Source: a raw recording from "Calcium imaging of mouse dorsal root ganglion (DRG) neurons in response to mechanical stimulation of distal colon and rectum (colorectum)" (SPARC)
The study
The authors image calcium in mouse dorsal root ganglion (DRG) neurons while applying mechanical or chemical stimuli to the attached colorectum, to characterise colorectal afferents and map their positions in thoracolumbar and lumbosacral ganglia.

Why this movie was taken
It is one of many recordings across ganglia, mice and stimuli, not selected for its content, so it may be uneventful. It shows a live ex vivo T13 ganglion from a female mouse, 18.5 weeks, zymosan group (not explained in the record). VGLUT2 sensory neurons express GCaMP6f (brighter when calcium rises); only a small share of a ganglion's neurons serve the colon. The stimulus, inferred from the file name, is probably graded colorectal distension (15 to 60 mmHg); onset times are not recorded. Widefield. Top: fluorescence as deposited, reduced in size. Bottom: same field, aligned, each spot's rise over its baseline relative to its surroundings (black none, white 6%), lightly smoothed; it hides field-wide changes, and movement, focus shifts or debris can light it up. Rings or crescents appearing when tissue shifts are probably dust on the optics. 175 frames, 0 to 34.8 s, one in 12 of 2100 kept, so brief events can be missed. Scale unknown.

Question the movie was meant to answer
Does any neuron in this ganglion change its calcium signal during the recording, and if so, where and when?

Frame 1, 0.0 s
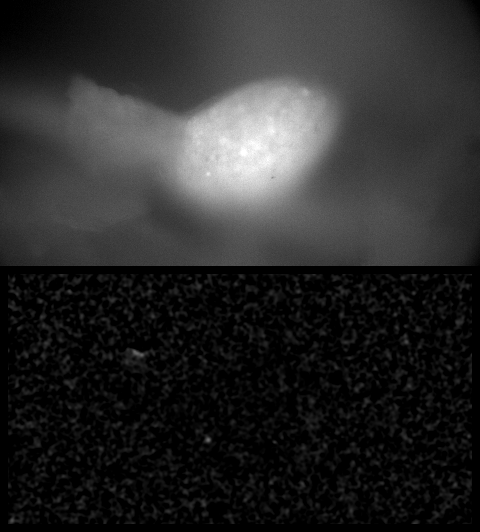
The T13 ganglion is an oval packed with sensory cell bodies, joined at one end to a paler, ragged sheet of tissue that is probably nerve or root with its connective sheath. Each DRG neuron sends one axon branch to the periphery and another to the spinal cord. When the colorectum is stretched, mechanically gated channels in a colonic afferent's endings depolarise it. The resulting spikes travel along the axon and can invade the soma, where voltage-gated channels admit calcium and GCaMP6f brightens. Such signals typically rise within a fraction of a second and decay over about a second or more. Distension, if that is the stimulus, should therefore light only the few somata that serve the colon.

At the start most neurons appear to be at rest: the ganglion glows diffusely, with a few brighter somata, which may reflect more reporter, higher resting calcium or a shallower position rather than firing. One compact spot near the lower margin, on the nerve side, sits slightly above its baseline and coincides with a small bright body in the fluorescence. It could be a neuron with mildly raised calcium, but a slight focus change could do the same. The weak patch on the edge of the attached tissue lies outside the ganglion and is probably movement.

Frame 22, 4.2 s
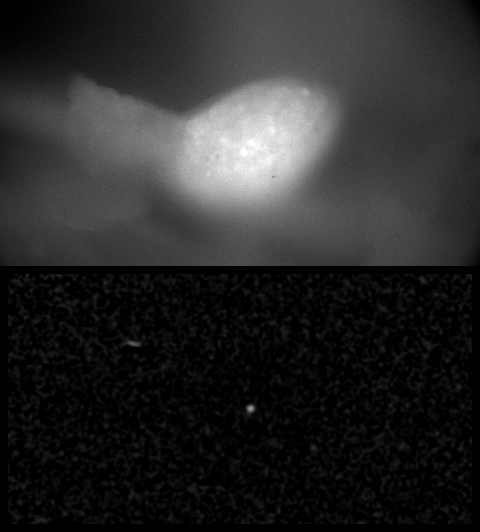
Two neurons become active one after the other, and a third may stir, while most of the ganglion stays quiet. The small soma near the lower margin brightens further by 0.2 s, stays raised until about 2.4 s, fades quickly to 3.2 s and keeps dimming to 4.2 s; its bright spot in the fluorescence dims too. Other somata keep their contrast, so this is a calcium transient rather than the focus change I suggested earlier. Its plateau of at least two seconds probably reflects a train of spikes, with calcium then pumped out or buffered.

As it fades, a second neuron near the centre of the ganglion starts to rise at about 2.6 s and peaks at 4.0 to 4.2 s, roughly 3% above its surroundings in the fluorescence. A climb of about 1.5 s is slow for a single spike, so this too is probably a train. The staggered timing could mean different thresholds to a stretch, or spontaneous firing; without an onset time neither can be chosen. On the side away from the nerve, a weak, soma-sized spot appears from about 0.8 to 1.4 s, with a rise of about 1% in the fluorescence; alone it could be a brief calcium rise or noise. The attached tissue's edge only flickers, as movement would.

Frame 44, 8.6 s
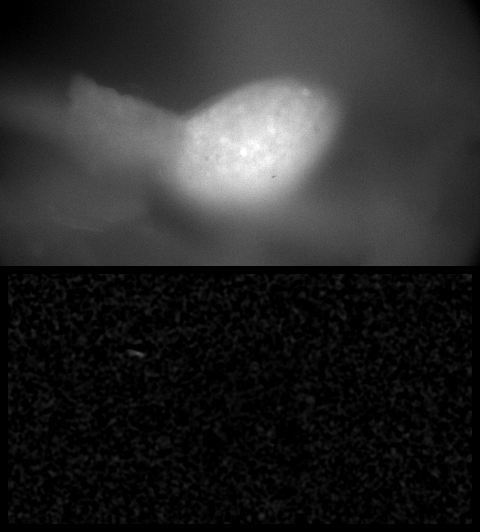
The central neuron stops firing or slows sharply, and the ganglion quietens. Its GCaMP6f signal has halved by about 4.8 s and is back at baseline by about 6 s, so the whole transient, from its start near 2.6 s, lasts about three and a half seconds. A fall spread over nearly two seconds fits calcium being buffered, pumped out and taken up by organelles as spikes slow or stop, slowed further by the reporter's own unbinding.

The lower-margin neuron keeps dimming to about 5.2 s, then its soma brightens again by about 3% around 6.8 to 7.4 s and sinks back by 8.4 s. Most of this happens below the level from which the relative signal is counted, so it barely shows there, but nearby somata do not share it. The cell's calcium therefore seems to wander up and down rather than return to a fixed resting level, which fits irregular ongoing firing at least as well as an adapting response to stretch.

The weak spot away from the nerve, first seen near 1 s, returns in the same place from about 6.2 to 7.0 s with a rise of about 1%. A compact signal recurring at one point is more like a neuron than noise, though still weak. The attached tissue's edge keeps shifting, probably with movement of the preparation.

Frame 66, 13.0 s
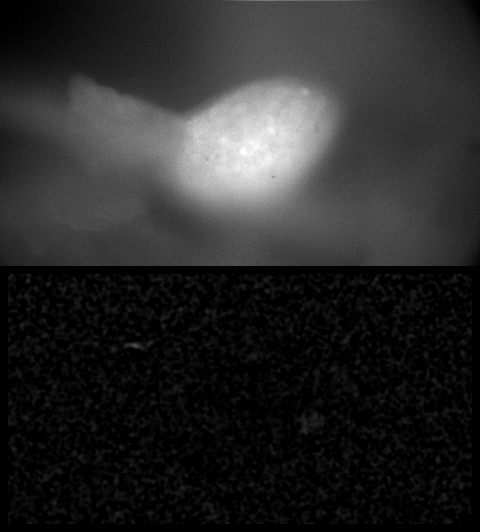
A third neuron, on the side of the ganglion away from the nerve, very probably fires a burst. Its compact, soma-sized signal starts near 8.6 s, peaks at 9.2 to 9.4 s and fades slowly, gone by about 11.8 s; the fluorescence there rises by about 2%. It sits where weaker rises appeared near 1 and 6.6 s, and neither the ganglion's small shifts nor neighbouring structures follow it, so calcium entry in one recurrently active cell is the best reading. A fourth, weaker soma between the centre and the lower edge rises for only about half a second, near 8.8 to 9.2 s, with about 1.4% in the fluorescence; a few spikes would do that, but one brief rise is less certain.

A broader, weaker patch appears beside the third cell, nearer the ganglion's lower edge, from about 10.8 to 13.0 s. It rises by only about 1%, and the ganglion is almost still as it starts, so a deeper, out-of-focus neuron is possible, but a change at the sloping margin cannot be excluded.

The lower-margin neuron brightens briefly again around 9.4 to 9.6 s, then falls to its lowest level so far by 13.0 s, probably as its firing stops or slows. The central neuron stays at rest. Activity remains sparse and staggered.

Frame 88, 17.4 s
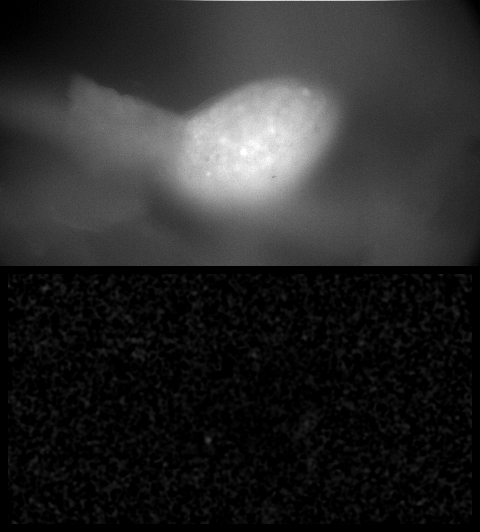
The small neuron near the lower margin, on the nerve side, becomes active again. Its soma starts to brighten at about 14.0 s, holds roughly 5% above its 13.0 s level from 14.8 to 15.8 s, sags slightly to 17.0 s and is rising again at 17.4 s, with a bright body in the fluorescence that was missing at 13.0 s. Other somata do not become sharper or brighter with it, so a focus shift cannot explain the rise. Between the two peaks the soma gives back only about a fifth of its gain, so it probably keeps firing slowly, with calcium never fully cleared. Repeated, irregular rises in one cell look more like ongoing firing than a single adapting response, but do not show whether a stimulus drives it.

The broad patch away from the nerve wavers and changes shape, while a relative dip opens beside it around 16.6 s; deeper out-of-focus cells or slow change at the margin would look alike. The compact third neuron there is silent. A faint spot at the ganglion's upper edge is present from about 13 to 15 s, rising by 1 to 2%; it comes as the ganglion shifts very slightly, so it may be edge movement or a weakly active cell. The central neuron shows no second transient.

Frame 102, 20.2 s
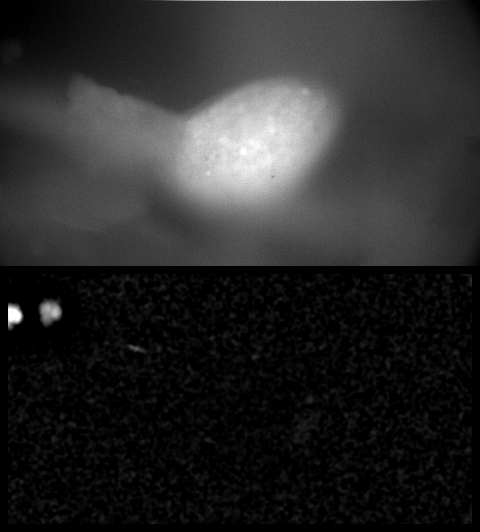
The small neuron near the lower margin passes the peak of its latest burst. Its GCaMP6f signal strengthens from 17.4 to 17.8 s, weakens by 18.4 s and rises a little again around 19.6 to 20.0 s. Other somata stay unchanged, so this is calcium being cleared after a group of spikes. The soma does not fall back to its low level of 13.0 s; it settles several per cent above it, probably because slow firing continues between bursts.

The third neuron, away from the nerve, probably becomes active again. A compact spot at the place that rose at 9.2 s appears by 18.8 s, is strongest near 19.2 s at about 1% in the fluorescence, and lingers weakly at 20.2 s. Its return to the same point makes a recurrently active cell more likely than movement.

The broad patch beside it persists, diffuse and wavering, and cannot be assigned to a cell. The streak on the attached tissue follows its edge, as movement would. The two strong blobs at 20.2 s lie outside the ganglion; they are probably one loose body entering the bath, shown at two successive positions by temporal smoothing.

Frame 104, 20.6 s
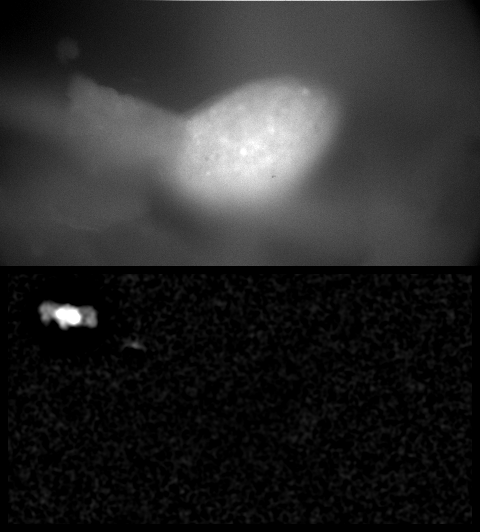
The ganglion's neurons quieten over this 0.4 s, and no new burst begins. The lower-margin neuron's small rise of 20.0 s fades by 20.6 s, and the spot at the third neuron, away from the nerve, weakens at the same time. The other somata keep their sharpness and brightness, so this is probably calcium being cleared in these two cells rather than a focus shift. The central neuron stays at rest.

The strong signal beyond the attached tissue comes from a faint, round, out-of-focus body crossing the bath. It travels more than a third of the ganglion's length in 0.4 s, far too fast for a crawling cell, so bath flow probably carries it. It is probably a loose particle or a shed cell, and its brightness says nothing about neuronal calcium. The attached tissue's edge still flickers with movement, and the broad patch away from the nerve weakens.

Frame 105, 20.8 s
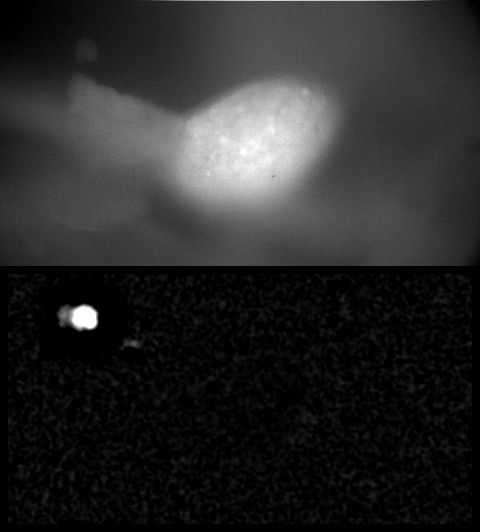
The ganglion's neurons stay quiet over these 0.2 s. No soma shows a new compact calcium rise; the lower-margin neuron and the third cell, away from the nerve, stay low after their last small rises, and the central neuron is at rest. The somata keep the same sharpness and brightness as at 20.6 s, so nothing suggests a focus shift.

The loose body keeps drifting through the bath beyond the attached tissue, toward the ganglion's side. It now covers only about a tenth of the ganglion's length in 0.2 s, slower than the pace I gave earlier, and stays rounded and out of focus. A particle or shed cell carried in an uneven current would slow like this. A calcium signal spreading through tissue is unlikely, because the body lies in open bath and is visible in the fluorescence at each position. The attached tissue's edge still only flickers with movement.

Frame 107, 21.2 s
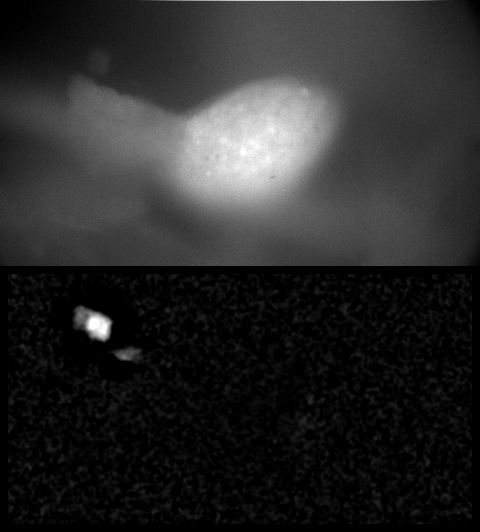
Most of the ganglion's neurons remain quiet over these 0.4 s, but the third neuron, away from the nerve, may be starting again. A weak compact spot returns at its place by 21.2 s, rising by about 1% in the fluorescence, while the broad patch beside it stays diffuse. The lower-margin neuron only flickers and the central one stays at baseline.

The loose body moves in steps: it barely shifts from 20.8 to 21.0 s, then drifts by roughly a tenth of the ganglion's length by 21.2 s, toward the ganglion and the attached tissue's edge. Uneven or pulsing bath flow could carry a particle or shed cell this way. Its weaker relative signal at 21.2 s is probably the temporal smoothing spreading it over two positions, not falling calcium. The patch on the attached tissue's edge strengthens, with a dark dip beside it. A shifting edge would do this, but so would the approaching body blended in by smoothing; neither is a calcium signal.

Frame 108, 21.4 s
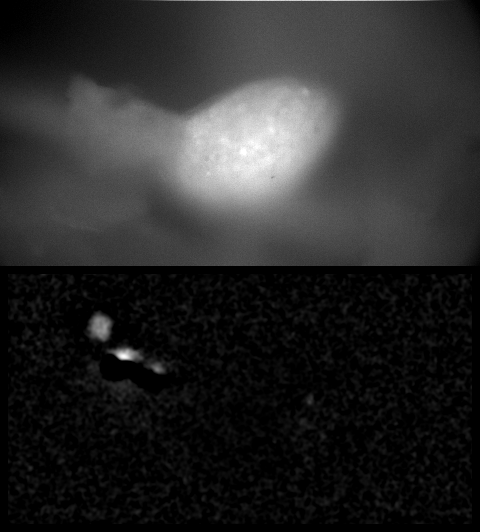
The third neuron, away from the nerve, is probably entering another bout while the rest of the ganglion stays quiet. Its small spot strengthens at 21.4 s in the place of its earlier rises, with just over 1% in the fluorescence, too little to see by eye against the bright ganglion. The return to one fixed, soma-sized point favours a weak calcium rise over tissue movement. The lower-margin and central neurons stay low.

The loose body has probably drifted onto the attached tissue's edge. It no longer stands out in the bath, and a dark notch appears in that edge. The relative signal brightens just outside the edge and dips just inside it, as expected if the body scatters light over dark bath but shades brighter tissue beneath. The signal left in the bath is probably temporal smoothing holding its previous position. A local fold in the sheath could look similar. Calcium could not explain the notch. The edge-and-dip pairing at 21.2 s was probably this arrival, blended in by smoothing.

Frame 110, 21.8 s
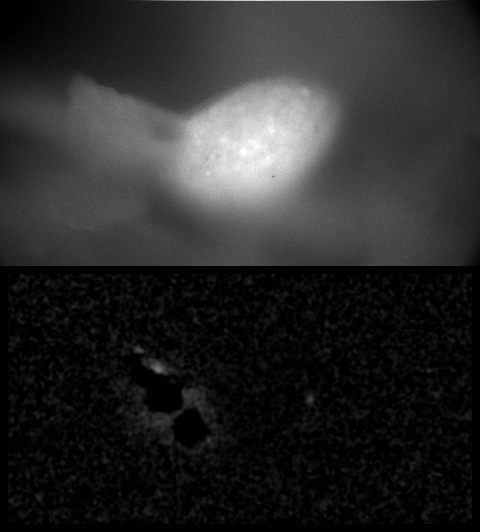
The third neuron, on the side away from the nerve, stays active while the rest of the ganglion is quiet. Its spot stays compact and in the same place through 21.8 s and strengthens, with nearly 2% in the fluorescence, while the broad patch around it fades. A growing signal at one soma-sized point, where earlier rises occurred, is very probably calcium entering that cell faster than it is cleared. The lower-margin neuron and central neuron stay low.

The loose body crosses the attached tissue as a shadow, reaching the neck where it joins the ganglion by 21.8 s. The notch in the edge fills in behind it, which rules against the sheath fold I considered earlier. The pair of dark holes in the relative signal is probably this one body at successive positions, joined by smoothing. The faint rim around them probably comes from comparison with shaded surroundings, not calcium. If it drifts over the ganglion, its shading could mask or mimic changes in nearby somata.

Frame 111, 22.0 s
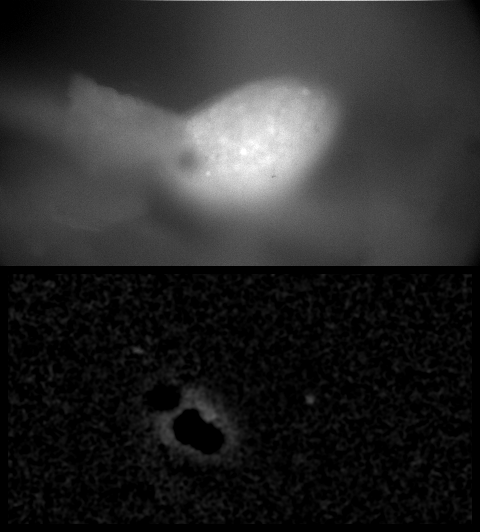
The third neuron, away from the nerve, remains active, and no other cell gives a clear new burst. Its spot stays compact and in place, slightly stronger than at 21.8 s, with a rise of 1.5 to 2% in the fluorescence. Having lasted from 21.2 s while the drifting body is far away, it cannot be that body's shadow, so continuing calcium entry in one soma is the best reading.

The loose body has crossed the neck onto the ganglion's nerve-side margin, covering about a quarter of the ganglion's length in 0.2 s, so bath flow probably still carries it. It darkens the somata beneath it, which means blocked light rather than falling calcium. The broad rim around it, including its brighter inner side, is probably that local comparison again, not neurons firing together. The lower-margin soma remains visible just beyond the shadow, but its relative signal is now unreliable. The streak on the attached tissue's edge is weak again; it has flickered throughout, so this says little about the body.

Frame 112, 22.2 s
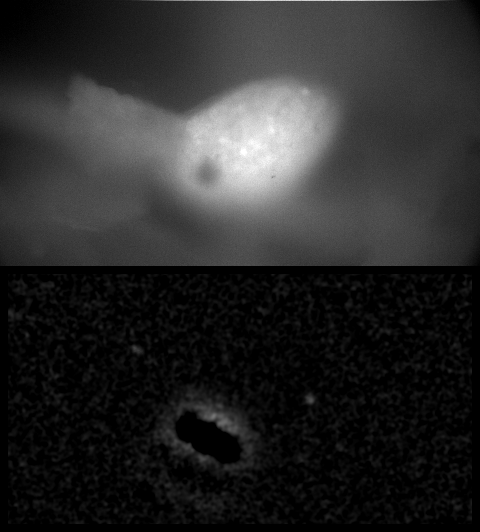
The small neuron near the lower margin can no longer be read because the drifting body now covers it, while the third neuron, away from the nerve, stays active. The lower-margin soma, visible just beyond the shadow at 22.0 s, is hidden at 22.2 s. This is blocked light, not falling calcium, so a burst here could be missed. The body covers about a sixth of the ganglion's length in these 0.2 s, a little over half its previous pace, which fits uneven bath flow. The uneven rim around its shadow is still best explained by the local comparison, because the somata there do not brighten individually.

The third neuron's spot stays compact, in place and slightly stronger, about 2% up in the fluorescence. A rise that builds for roughly a second fits spikes arriving faster than calcium is cleared. The central neuron shows no burst of its own.

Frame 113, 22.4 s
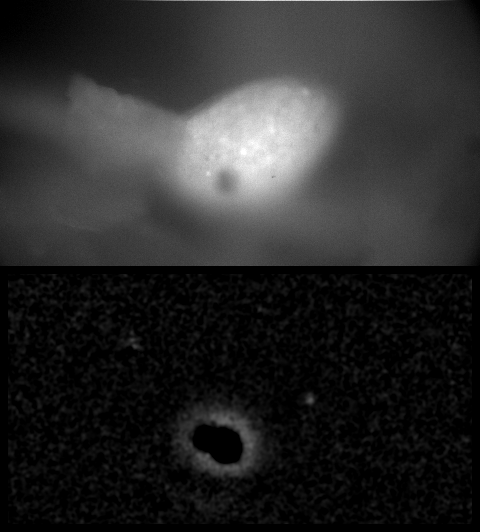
The lower-margin neuron is visible again at 22.4 s, as a compact bright soma just behind the drifting body. Its return confirms that the body was only blocking its light. Whether it fired while covered, or is firing now, cannot be judged: the relative signal there is still blacked out, probably by smoothing with the body's previous position, and a bright soma beside a shadow may be just its usual brightness.

The body moves about an eighth of the ganglion's length along the lower margin, a little slower than before, so bath flow probably still carries it. The rim travels with it and has become more even, which fits the local comparison rather than somata firing.

The third neuron, away from the nerve, holds its signal for a second or more, still about 2% up in the fluorescence and far from the shadow. A sustained calcium rise in that soma is very probable. The central neuron shows no burst of its own.

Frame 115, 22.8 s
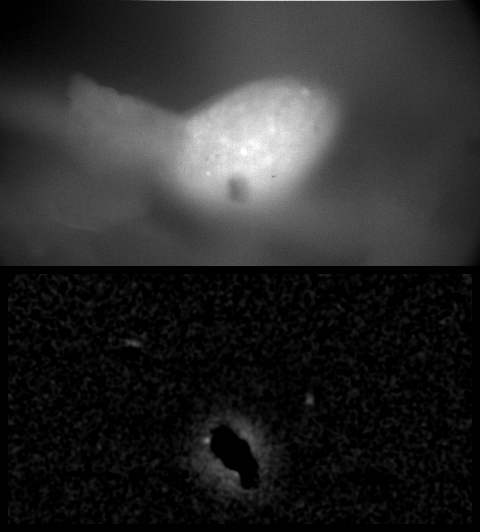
The small neuron near the lower margin may be in another bout. Once the shadow clears it, a compact spot appears at its soma at 22.6 s and persists at 22.8 s, standing above the surrounding rim. The local comparison should lift neighbouring somata about equally, so a calcium rise from a few spikes is plausible. The shadow's edge is still very close, though, and the onset was hidden, so this is less certain than its earlier bouts.

The third neuron, away from the nerve, stays active in place; it is a little weaker at 22.8 s, but by no more than its frame-to-frame variation. The central neuron stays at rest.

The loose body barely moves until 22.6 s, then drifts toward the lower margin. Its shadow becomes notched, probably because an irregular fragment is tumbling in the flow. The attached tissue's edge streak is visible again with the body elsewhere, so tissue movement must contribute to it.

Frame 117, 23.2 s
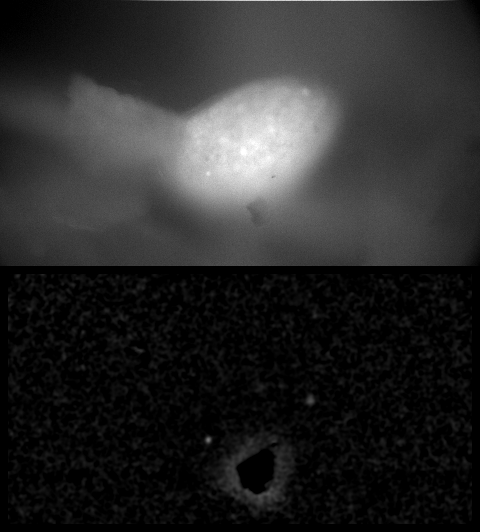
The small neuron near the lower margin is very probably in another bout. Its compact calcium signal persists at 23.0 s and stands alone by 23.2 s, after the shadow and its rim have moved away, so the local comparison I worried about at 22.8 s can no longer account for it. Equally bright somata nearby show no such rise, which argues against a focus shift. Having held for at least 0.6 s since it was uncovered, the signal suggests a few spikes still admitting calcium, or the reporter's slow decay. Recurrent bursting fits this cell, but whether distension drives it remains unknown.

The third neuron, away from the nerve, also stays active in place, now for about two seconds and still about 2% up in the fluorescence. Slow, continuing spikes would hold calcium at a plateau like this. The central neuron stays at rest.

The loose body drifts off the ganglion's lower margin, uncovering the somata there.

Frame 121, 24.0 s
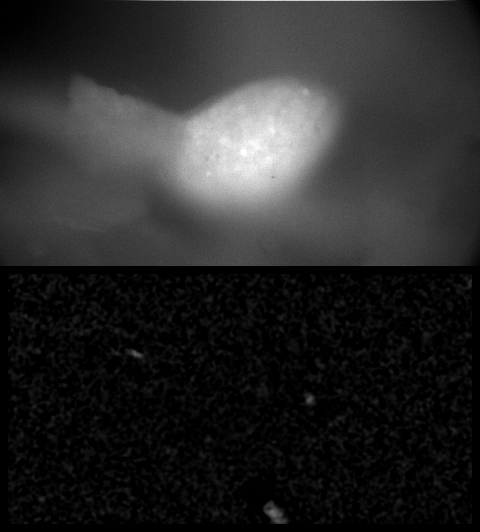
The small neuron near the lower margin ends this bout. Its compact GCaMP6f signal holds through 23.4 s, weakens sharply by 23.6 s and is almost gone by 23.8 s, and its soma also dims in the fluorescence. Having stayed raised for at least 0.8 s after being uncovered, it probably clears calcium once the spikes stop. The fall is quick and a very small tissue shift happens at the same moment, so movement may exaggerate it; a faint signal is back at 24.0 s.

The third neuron, away from the nerve, does not fall with it, remaining compact and in place for almost three seconds and still 2 to 3% up in the fluorescence. Different time courses in two cells argue against one shared movement, so a sustained calcium rise there is very probable. The central neuron stays at rest.

The loose body swings back onto the margin at 23.4 s, so its departure at 23.2 s was only partial, then leaves by 23.8 s. In the bath it probably scatters light again. The tiny spot by its shadow matches a fixed dark speck, not a firing neuron.

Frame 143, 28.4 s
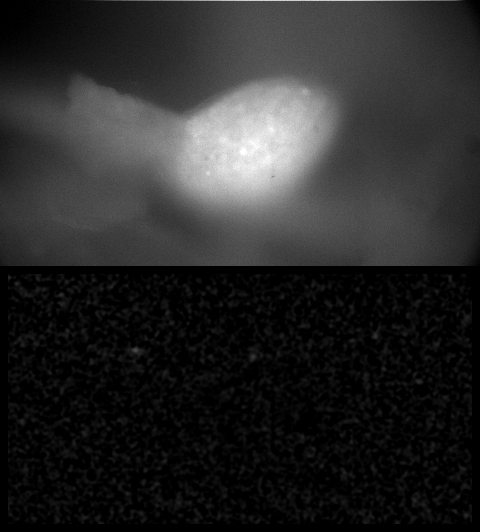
The small neuron near the lower margin fires again almost at once. Its compact GCaMP6f signal climbs from 24.2 s, is strongest at 25.6 s and has dropped by 26.4 s; a smaller rise follows around 26.8 s, and it is low at 28.0 to 28.2 s. Spikes admitting calcium that is then cleared would look like this. The loose body has moved well away, so shading cannot explain these rises, which also makes the previous bout more believable. Even at 28.0 s the soma is brighter than at 13.0 s, so the cell may never fall quite silent. Bursting recurs at irregular intervals, whether driven by distension or arising spontaneously.

The third neuron, away from the nerve, starts to fade after about 25.0 s and is gone by about 26.4 s, ending a rise of roughly five seconds. It fades while the lower-margin neuron is still strong, so the two do not follow one shared focus change. A decline of about a second fits calcium clearance after sustained firing.

A faint spot at the ganglion's upper edge, where one appeared near 14 s, is present from about 25.6 s and remains at 28.4 s. It again comes with a very slight shift of the ganglion, so edge movement or a weakly active cell are both possible. The central neuron stays at rest.

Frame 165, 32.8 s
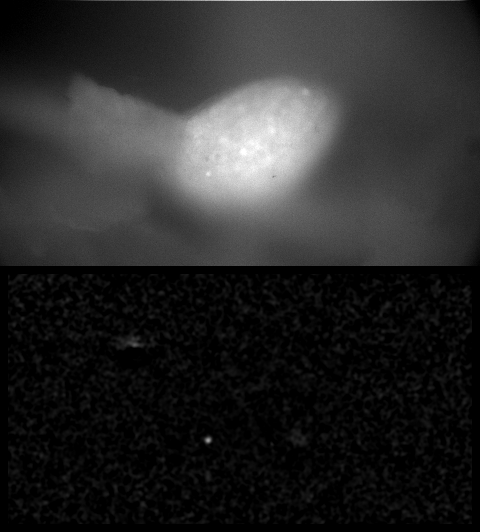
The small neuron near the lower margin enters a long active period, and its calcium climbs instead of quickly clearing. Its compact GCaMP6f signal returns at 28.6 s, holds at a moderate level through 31.0 s, then climbs steeply to a peak at 31.8 s and stays strong at 32.8 s, when its soma is also clearly brighter in the fluorescence than at 28.4 s. Repeated spikes arriving faster than calcium is cleared would add up this way, so its firing is probably sustained and then accelerates. A rising stretch of the colon could drive that, but so could spontaneous bursting.

Tissue shift does not explain the rise: the ganglion makes its small shift near 30.3 s, well before the climb, and the other somata stay as sharp and bright as before. The attached tissue's edge brightens with a dip beside it by 32.8 s, as it does when it moves. The broad patch away from the nerve returns diffusely from about 31.8 s without sharpening into a soma, and the third neuron near it is silent. The faint upper-edge spot fades by about 29.4 s; a short rise is what a weakly active cell would give, so this does not settle whether it is one. The central neuron stays at rest.

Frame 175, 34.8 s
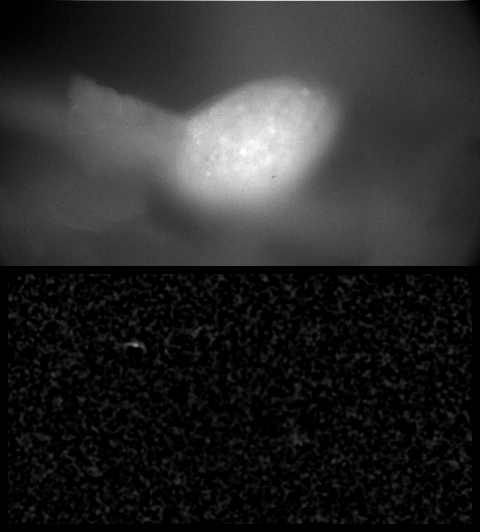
The small neuron near the lower margin ends its longest well-defined bout, probably because its spikes slow or stop and calcium is cleared faster than it enters. Its GCaMP6f signal stays strong through 33.8 s, then declines steadily through 34.4 s and hardly stands out at 34.8 s. Its soma also dims by about 3% while nearby somata stay about as bright, yet remains several per cent brighter than at 13.0 s. The last frame is noisier, so a small residual rise could be hidden. The decline takes about a second and fits calcium extrusion and buffering plus the reporter's slow unbinding.

The broad patch away from the nerve stays diffuse and, if anything, strengthens, and the attached tissue's edge keeps shifting; neither follows this neuron's decline, which argues against one shared movement.

Over the recording, this neuron's calcium rises and falls repeatedly, the central neuron is active once, and the compact cell away from the nerve is very probably active several times; the broad patch and the upper-edge spot remain unassigned. Without stimulus times, distension-driven and spontaneous firing cannot be separated.

